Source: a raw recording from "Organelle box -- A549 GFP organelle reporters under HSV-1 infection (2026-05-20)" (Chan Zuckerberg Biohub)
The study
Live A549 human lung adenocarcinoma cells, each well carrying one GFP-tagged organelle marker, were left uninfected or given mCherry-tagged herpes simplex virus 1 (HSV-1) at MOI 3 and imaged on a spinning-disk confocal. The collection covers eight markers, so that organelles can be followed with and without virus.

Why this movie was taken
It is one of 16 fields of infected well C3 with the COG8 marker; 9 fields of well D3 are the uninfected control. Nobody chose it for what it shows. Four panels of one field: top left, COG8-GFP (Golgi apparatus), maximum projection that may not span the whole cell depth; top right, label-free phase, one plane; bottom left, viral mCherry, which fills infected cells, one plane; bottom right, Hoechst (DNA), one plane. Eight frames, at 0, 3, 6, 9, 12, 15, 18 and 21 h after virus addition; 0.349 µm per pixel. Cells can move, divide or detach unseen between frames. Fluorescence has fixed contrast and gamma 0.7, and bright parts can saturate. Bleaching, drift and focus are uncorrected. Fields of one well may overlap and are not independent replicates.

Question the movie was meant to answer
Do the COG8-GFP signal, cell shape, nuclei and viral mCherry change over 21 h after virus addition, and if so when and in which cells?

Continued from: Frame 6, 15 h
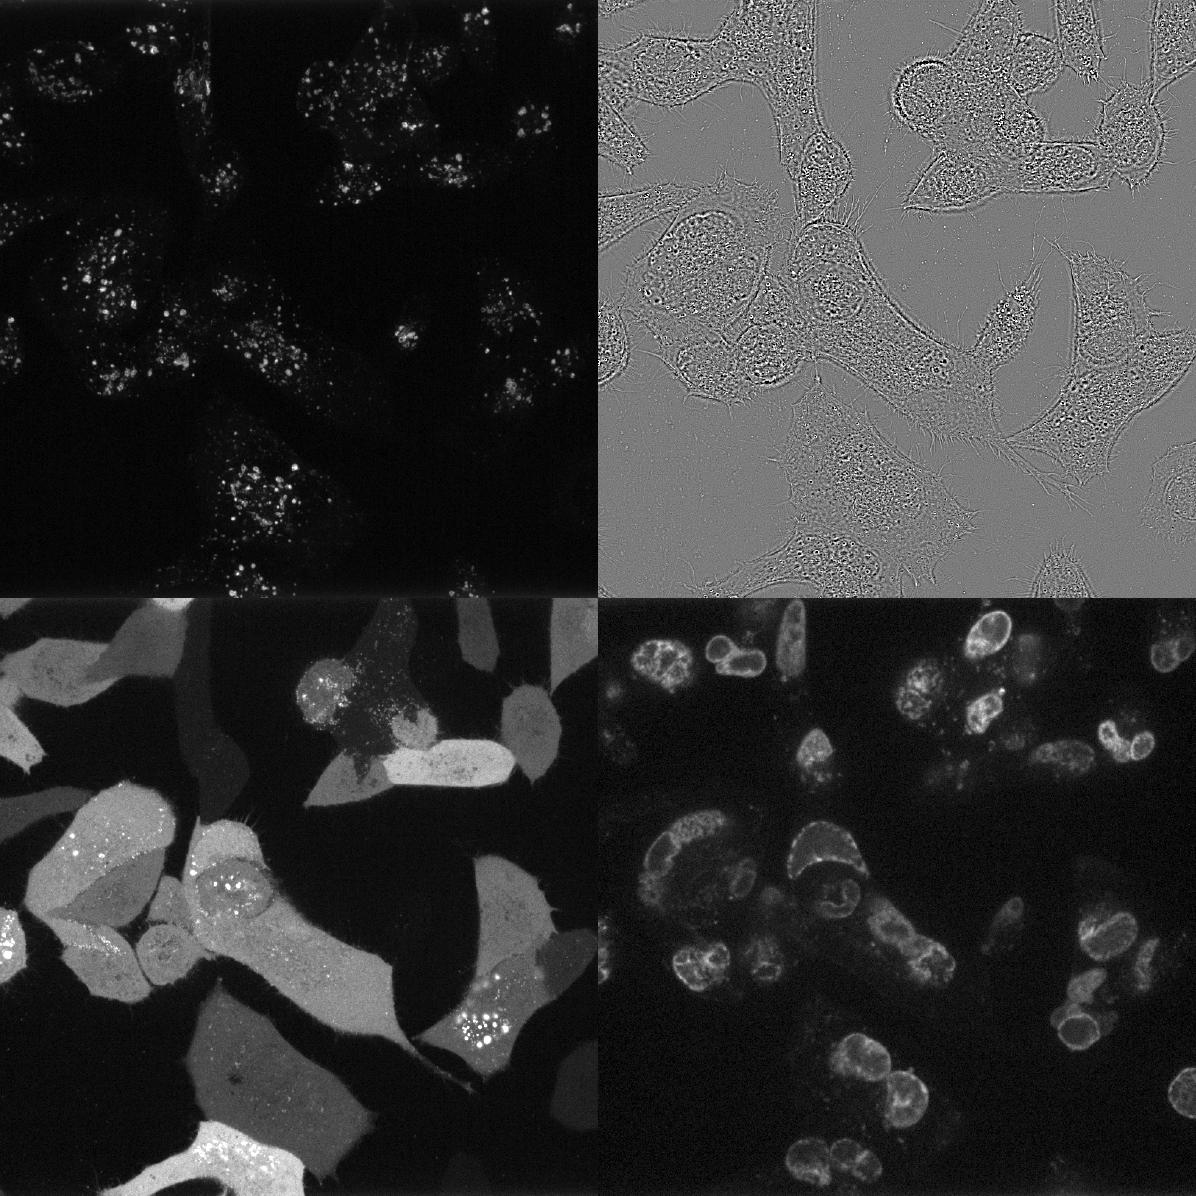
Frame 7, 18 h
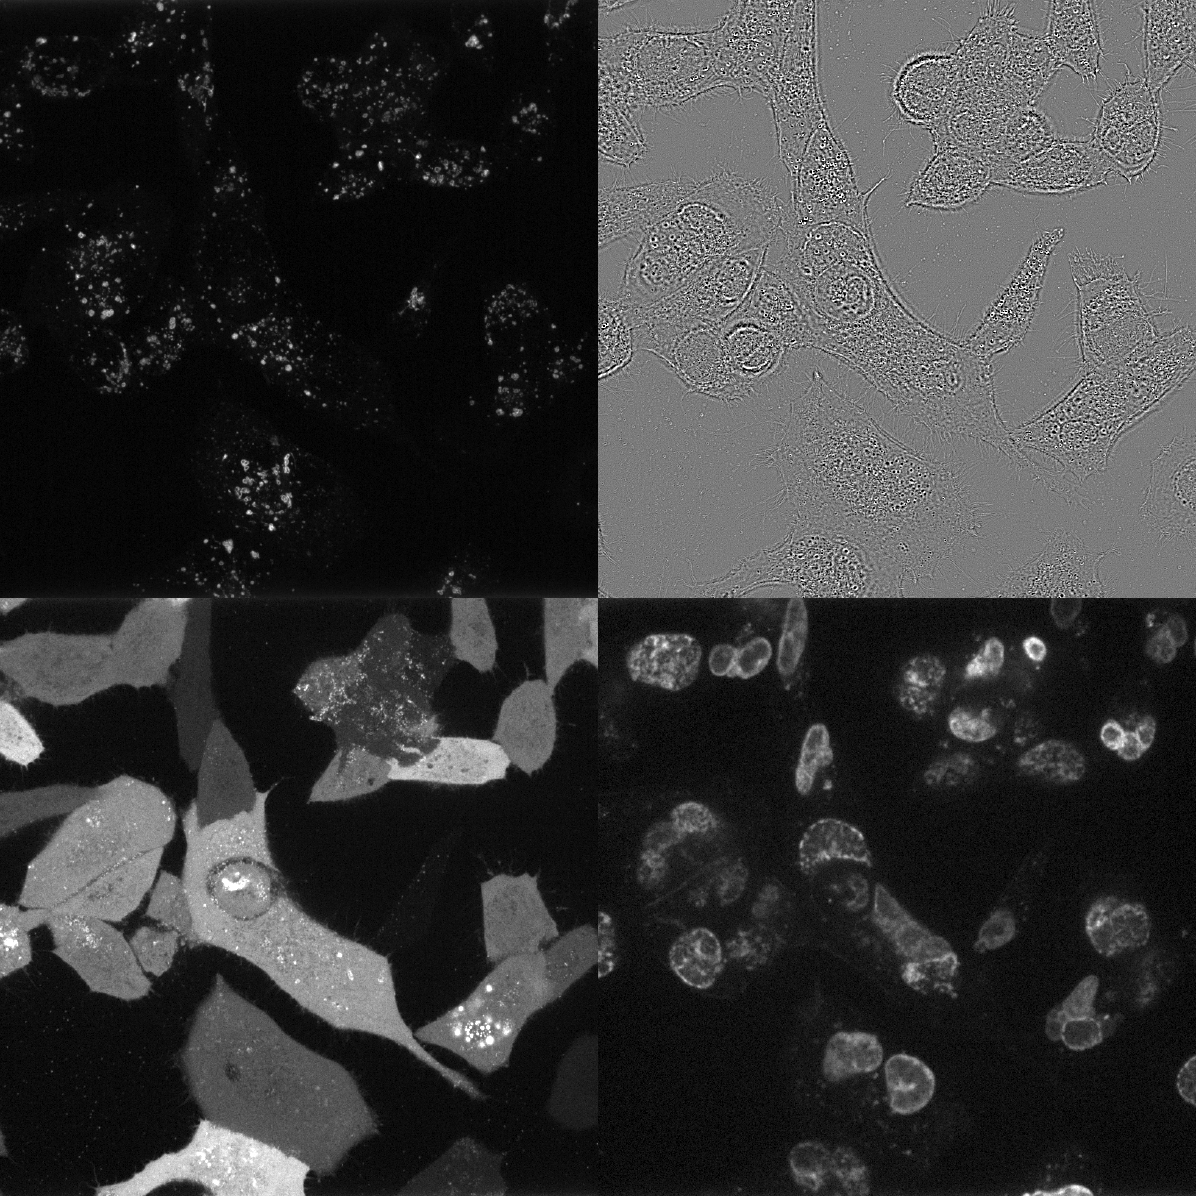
Host chromatin is breaking up in many infected nuclei. The syncytium's crescent nucleus, rimmed at 15 h, now has Hoechst specks through its interior, and one nucleus in the upper-left island has swollen and filled with specks. Growing replication compartments may be piercing the marginalized chromatin; gaps in that layer are known late in HSV-1 infection (PMC5378911). Nuclear death is the alternative.

Cell fusion is probably occurring in the upper cluster too. Its very dim central cell has doubled its mCherry while the round cell beside it has dimmed and their puncta have intermingled, and the small bright cell on the other side has faded to a fringe. Mixing fits this, though residual differences suggest incomplete mixing or overlap. To the left of the first syncytium, a dimmer cell has caught up with its bright neighbour across an intact seam. The bright cell barely dimmed, so ongoing reporter synthesis explains this better than fusion.

The round cell within the syncytium now has a dark surrounding gap, supporting enclosure, probably in a vacuole. Its mCherry bodies have merged into an irregular mass, consistent with lysosomal coalescence.

COG8-positive membranes have become finer and more dispersed in the syncytium and upper cluster. The granular cell has elongated and shows barely detectable mCherry, suggesting delayed or weak infection; its Golgi remains mostly clustered. A small rounded cell beside the syncytium has shrunk.

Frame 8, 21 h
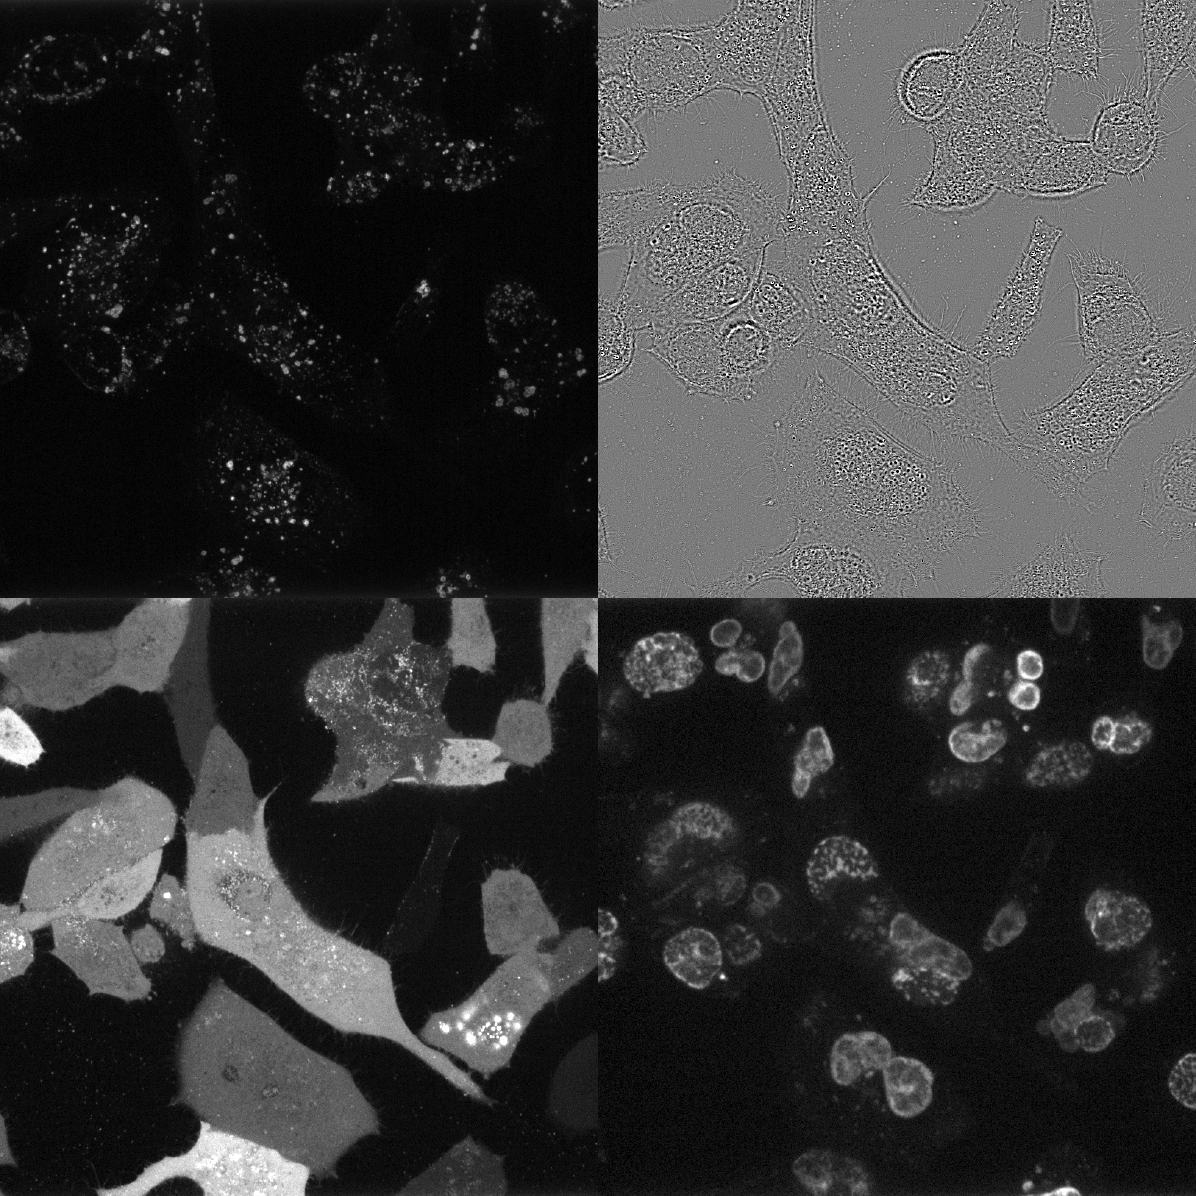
The round cell enclosed by the syncytium is losing its integrity. Its phase outline and most of the dark gap have gone, the irregular mCherry mass has given way to small puncta around its former edge, and its nucleus has fallen to faint Hoechst specks. A smaller core remains, still about a sixth dimmer than the syncytium and bordered by patchy dark spots. The cell may have merged with its host, been digested inside it, or died and partly left the focal plane. Its mCherry was already close to the syncytium's at 15–18 h, so brightness cannot prove mixing.

Fusion gains support in the upper cluster, whose lower-left cell has lost about a third of its mCherry and is now near the central cell's level, as dilution would cause. Its bright right-hand neighbour remains sharply bounded. In the left pair the lower cell is now clearly brighter across an intact seam, as expected of two separate cells making reporter at different rates.

The crescent nucleus has gone further, with bright specks throughout and little continuous rim. COG8-positive Golgi stays scattered in strongly infected cells, with some coarse, ring-like bodies suggesting swollen membranes. The barely positive granular cell still keeps its cluster. The small rounded cell beside the syncytium has shrunk further and is probably dying; its angular neighbour has changed little.

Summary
HSV-1 turns A549 cells into virus factories. Viral genes are expressed in the nucleus, and cytoplasmic membranes are known to supply the virion envelope. At 0 h no cell made mCherry; by 3 h one small cell may have begun, while most cells kept a compact COG8-positive Golgi beside the nucleus. By 6 h about six cells were clearly positive, and the sheet had already contracted into islands, including cells without detectable reporter. By 9 h most cells were positive, many Golgi had broken into dots, and several nuclei had chromatin at the rim, consistent with expanding replication compartments. By 12 h a multinucleate cell had appeared, probably through viral glycoprotein-driven fusion. Its Golgi cluster lasted until about 12 h and was scattered by 15 h. From 15 to 21 h Golgi dispersal persisted, chromatin broke into specks in many nuclei, mCherry bodies enlarged in some cells, a second cluster probably fused, and a cell enclosed by the syncytium lost its outline. Most strongly infected cells stayed attached, so the field shows prolonged late infection more than mass lysis.

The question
Largely answered. All four features change. Cell shape changes most clearly by 6 h, before most cells make detectable mCherry. Reporter is doubtful in one cell at 3 h, clear in about six at 6 h and present in most by 9 h. COG8-positive Golgi fragments in some cells at 6 h and widely at 9–15 h; separate pieces rise from about 55 to 120 at 9 h and 200 later, and their median area falls from about 31 to 2 µm². Rim-weighted chromatin appears at 9 h, and coarse specks spread from 12 to 18 h. Two uninfected fields stay nearly confluent, make no clear mCherry, keep most Golgi compact and do not develop widespread speckled nuclei, so imaging stress alone is unlikely. Mean COG8 signal about halves by 9 h here but stays level in those fields, so bleaching alone is also unlikely, though their rising cell number could hide some. The barely positive granular cell keeps its Golgi clustered at 21 h, supporting a link with strong infection; the tall cell's Golgi loosened at 9 h, before a trace of mCherry at 12 h. One infected and one control well cannot exclude well effects.

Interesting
1. The syncytium enclosed or overlay a round cell at 12–15 h, with its own nucleus bent into a crescent around it, and appeared to hold it in a vacuole at 18 h. By 21 h the cell had lost its outline and nucleus but left a dimmer core. This could be an entosis-like engulfment followed by fusion or digestion. Confidence is moderate for enclosure, low for the outcome. Membrane- and lysosome-labelled z-stacks every few minutes, with gB-null virus or ROCK inhibition, would test it.

2. Chromatin in several nuclei, including the syncytium's crescent nucleus, went from a rim at 12–15 h to scattered bright specks by 18 h and more fully at 21 h. Host chromatin may be breaking up as replication compartments merge, or the nucleus may be dying. The change is clear and largely absent from uninfected fields, its cause uncertain. Labelling viral DNA or ICP8, lamin and active caspase would separate these.

3. The granular cell stayed almost reporter-free, with only a trace from about 15 h, and kept its Golgi clustered among strongly infected neighbours. It may have received little virus, restricted it, or been too unhealthy to express it. One cell makes this weak evidence. Tracking many such cells, then staining ICP4 and counting viral genomes, would help.

